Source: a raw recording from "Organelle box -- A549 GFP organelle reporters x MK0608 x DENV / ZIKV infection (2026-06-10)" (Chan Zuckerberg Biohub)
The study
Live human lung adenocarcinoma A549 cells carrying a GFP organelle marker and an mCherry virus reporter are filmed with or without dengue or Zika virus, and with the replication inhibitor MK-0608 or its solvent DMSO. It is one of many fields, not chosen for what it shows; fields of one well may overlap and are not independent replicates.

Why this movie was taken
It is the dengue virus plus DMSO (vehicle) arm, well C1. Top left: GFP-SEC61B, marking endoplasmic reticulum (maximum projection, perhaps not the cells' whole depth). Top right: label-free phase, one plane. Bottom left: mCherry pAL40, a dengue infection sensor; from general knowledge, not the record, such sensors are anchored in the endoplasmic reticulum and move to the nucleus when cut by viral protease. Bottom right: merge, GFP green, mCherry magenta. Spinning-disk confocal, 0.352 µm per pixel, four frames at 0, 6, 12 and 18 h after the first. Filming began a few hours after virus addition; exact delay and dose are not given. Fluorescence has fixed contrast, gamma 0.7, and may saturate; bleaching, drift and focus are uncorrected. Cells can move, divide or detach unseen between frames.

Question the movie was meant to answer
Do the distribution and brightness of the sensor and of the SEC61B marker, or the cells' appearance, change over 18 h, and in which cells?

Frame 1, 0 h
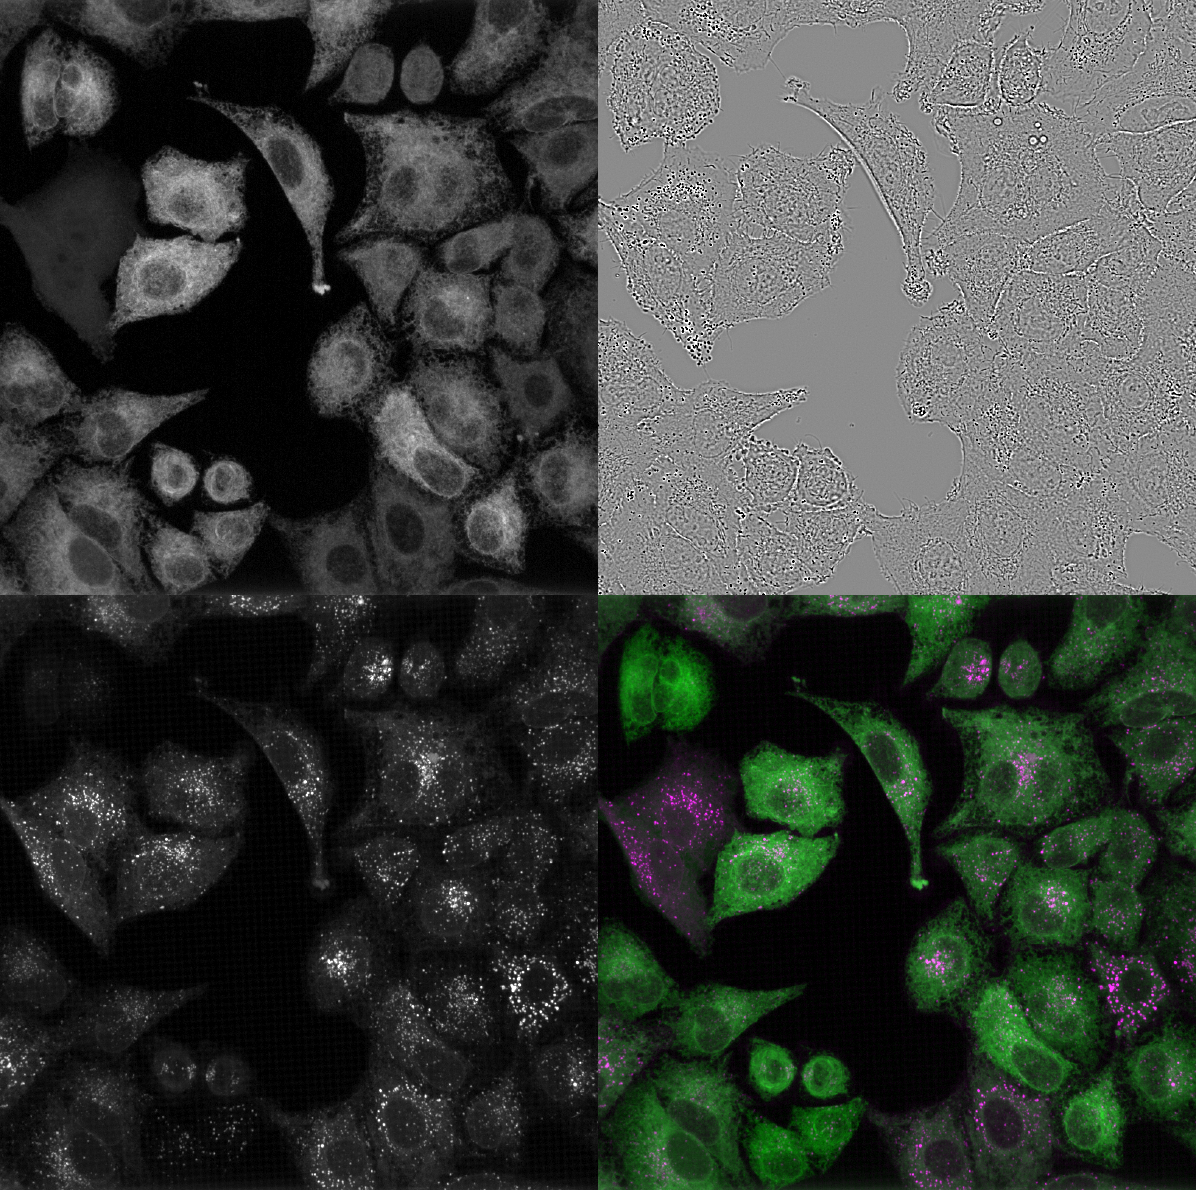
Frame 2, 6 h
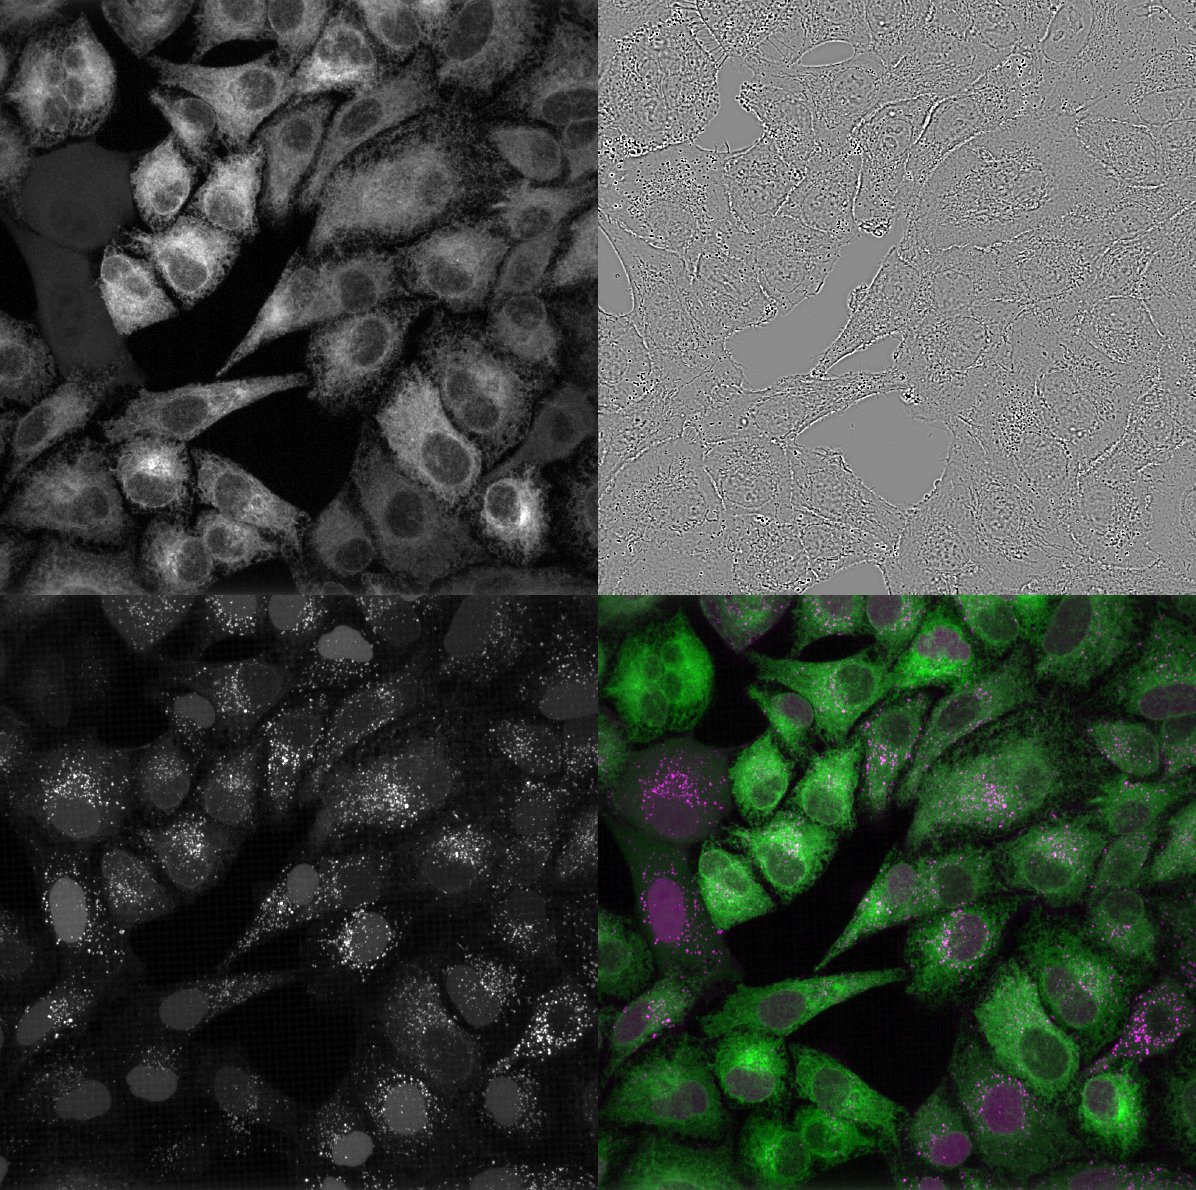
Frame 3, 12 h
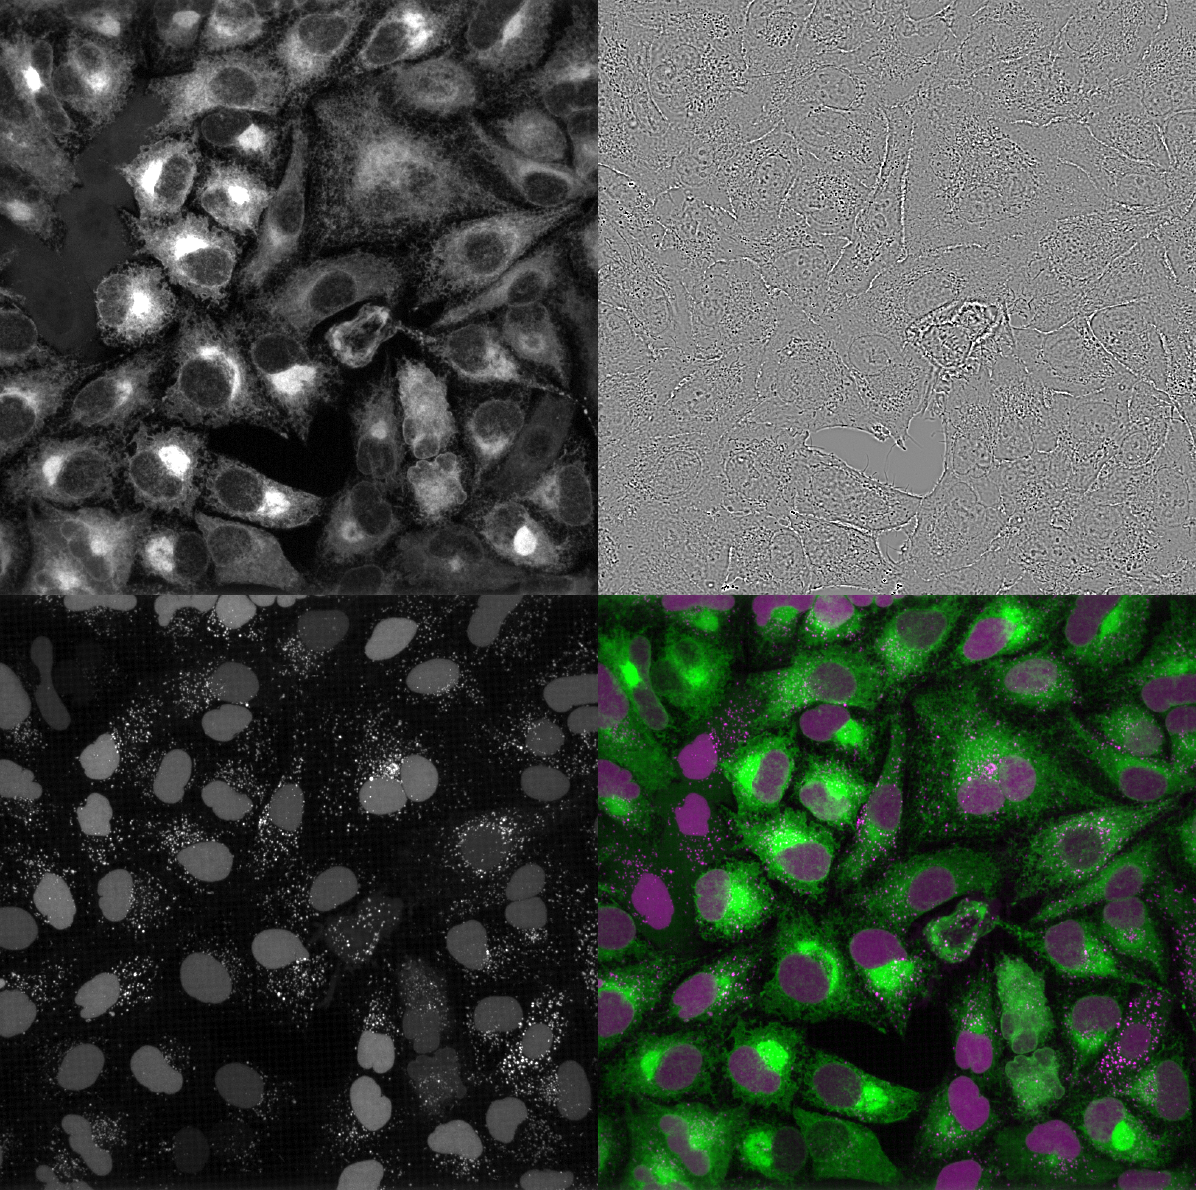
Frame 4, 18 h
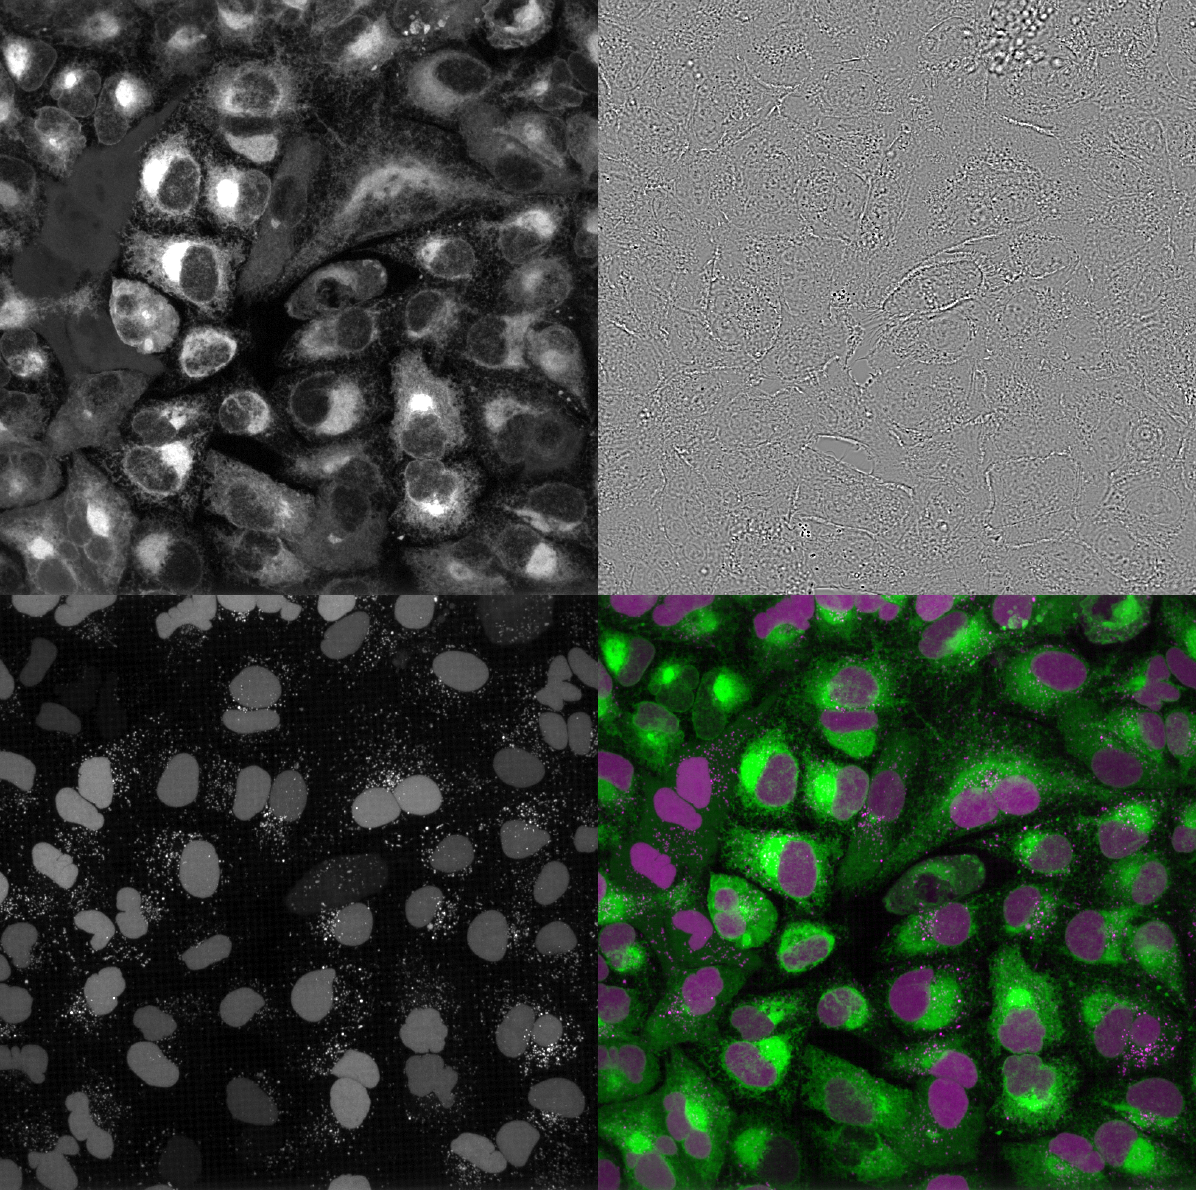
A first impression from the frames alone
An ER mass may disperse in a cell that already had one, possibly by passing through mitosis. Frames: at 12 h this cell has a sensor-filled nucleus and a broad SEC61B mass beside it. At 18 h, almost the same place holds a cell with diffuse ER and a lobed or double nucleus, next to a small SEC61B-bright cell. The other three cells of the group keep their masses. Established: the ER is reorganised and the nuclear envelope opens in mitosis. Inference: infected-cell ER condensation may be reversible and reset by division, which would be unexpected if the mass is a stable replication compartment. By position, this cell is a daughter born between 0 and 6 h, so a second division by 18 h would be rather early. Mass loss without division, or a nuclear abnormality, is therefore also possible. Cell identity across 6 h is inferred from position only.

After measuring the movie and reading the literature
Infected cell's ER clump fades, probably without division
In 4 of 37 dengue-infected cells checked, including the one reported, a bright clump of endoplasmic reticulum beside the nucleus clearly faded within six hours while a recognisable single nucleus persisted; in the reported cell division is unlikely, but the cause is untested.

The observation holds in a narrower form. At 12 h the lowest of four SEC61B-bright cells has a nucleus full of cleaved sensor and a saturated ER mass beside it. At 18 h the cell in its place is compact and smooth-edged, with GFP through its cytoplasm and two bright remnants. Saturated pixels fall from 281 to 14. Mass area falls by 69, 52 or 26% as the threshold is lowered, so the mass faded and broke up rather than vanishing. Outlined GFP falls 12% and the perinuclear median rises from 0.13 to 0.36, which suggests redistribution. Two neighbours roughly double their mass area in the same frames, so bleaching or focus is not the cause. A shape change within an incomplete projection could contribute and cannot be tested.

The suggested route, mitosis of this cell, is not supported. Its nucleus was two-lobed at 6 h, notched at 12 h and more deeply notched at 18 h. Nuclear area (1591 to 1583 px) and sensor total (327 to 353) are not halved, and the small neighbour's sensor is dimmer. Incomplete division remains possible.

The small neighbour may instead come from another mass-bearing cell: one large dim nucleus at 12 h is followed nearby by two small nuclei with matching sensor. At 6 h spacing that is inference only.

I viewed all 37 automatically matched mass-bearing cells from four dengue fields. Fading is clear in 4 (this cell, two in field_C_1_3, a partial one in field_C_1_11) and weak in 2; three other automated flags were rejected. Most of the rest keep or enlarge their masses. All fields share one well, and this is not a rate. The single uninfected and MK-0608 fields opened offered no comparable masses to lose.

I favour late cytopathic change, only at about 0.45. One fading cell in field_C_1_3 gains phase-bright vacuoles and shrunken cells lie near it. Against this, the reported cell has no vacuoles or blebs, and its sensor remains strongly nuclear. Cause, viability and replication state are untested.

The record has no paper. The nearest work opened, PMC10754076, shows how perinuclear flavivirus ER compartments form and converge; PMC9640912 shows ER signal rising with reporter translocation. In the passages read, neither describes late fading of an established mass. Frames every 5-10 min with full depth, DNA and death markers, then dsRNA staining, would decide.

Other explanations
1. M divided and the mass dispersed (first reader's idea), about 0.08. For: two-lobed nucleus, adjacent small cell. Against: lobing predates the loss; nuclear area and sensor total not halved; the neighbour's sensor mean is 0.172 against 0.223.
2. Mitosis without cytokinesis in M, about 0.07. For: deeper notch at 18 h (solidity 0.960 to 0.909). Against: notch present at 6 and 12 h. Not excluded.
3. Replacement or misidentification, about 0.10. Against: nuclear shape, sensor level and position agree.
4. Projection or shape change. The cell became more compact, and the maximum projection may not span its depth. A mass leaving the imaged depth, or thicker cytoplasm raising the surround, could produce part of the change; not testable. Neighbours in the same stack gain mass, so it is not a field-wide effect.
5. A DIFFERENT mass-bearing cell divided, giving the small neighbour, about 0.4. The 12 h cell at (205,382) has a large dim nucleus (2075 px, total 316) and an arc-shaped mass. At 18 h two small cells, (206,356) and (240,411), have sensor 0.172 and 0.169, areas 1139 and 1241 px, summed total 405. One has no clear mass, the other a weak crescent. Shrinkage or another origin not excluded.
6. Bleaching, focus or saturation alone: rejected; neighbours brighten together.

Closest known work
Nearest: PMC10754076 (opened by keyword passages). Live super-resolution of ZIKV-infected HeLa with an ER marker: ER clusters grow, merge and converge into perinuclear main replication compartments; most smaller clusters 'disappeared' as central ones were established; DENV also replicates in perinuclear compartments. Same: perinuclear ER condensation. Differs: the passages read describe formation; no late loss of an established mass, and no hit on mitosis or cell death. What is left as new: fading of an established dengue-associated mass in 4 of 37 cells.
PMC9640912 (opened by passages): DENV-infected U2OS, nuclear-translocating ER-anchored reporter, 20-min frames for 20 h; translocation from about 8 h and rising perinuclear ER signal. Same: sensor logic and ER rise. Differs: no loss of a mass in the passages read; the searched words death, division, mitosis, decrease had no match.
PMC7697661 (abstract opening only): ZIKV-infected neural progenitors form cytoplasmic vacuoles as death progresses; a lead for the cytopathic reading, other virus and cell.
PMC13337110 (abstract opening only): ER redistribution in mitosis; relevant to rivals 1 and 5.

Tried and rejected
- Of 9 automated loss flags among 37, 3 rejected on viewing: main (505,522) and field_C_1_11 (147,198) still carry masses; main (205,382) to (240,411) is not a secure single-cell match. field_C_1_3 (63,235), not flagged, also changes nuclear size and is not secure. 4 of 37 is not a rate: matching covered only part of the nuclei, and cells that died, divided or moved are under-represented.
- Against my reading: texture smoothing fell in M (0.225 to 0.171) but not in most other fading cells; no sensor leakage or vacuoles in M; mass area >0.5 fell only 26%; a tight mask gives an 11% smaller nucleus.
- In field_C_1_3 the micronucleus-marked cell (419,238) only dims (top 0.96 to 0.74) and keeps a mass; not counted.
- Fixed-ring values for merged nuclei (areas >2500 px) unused.
- Pair at (430,410)/(430,480), main: looks newly divided at 12 h without masses, has masses at 18 h. Its apparent parent had none at 6 h, so it shows formation after division, not dispersal through it.
- Searches for late disassembly or mitosis of flavivirus compartments found no direct report; open-licence papers only.

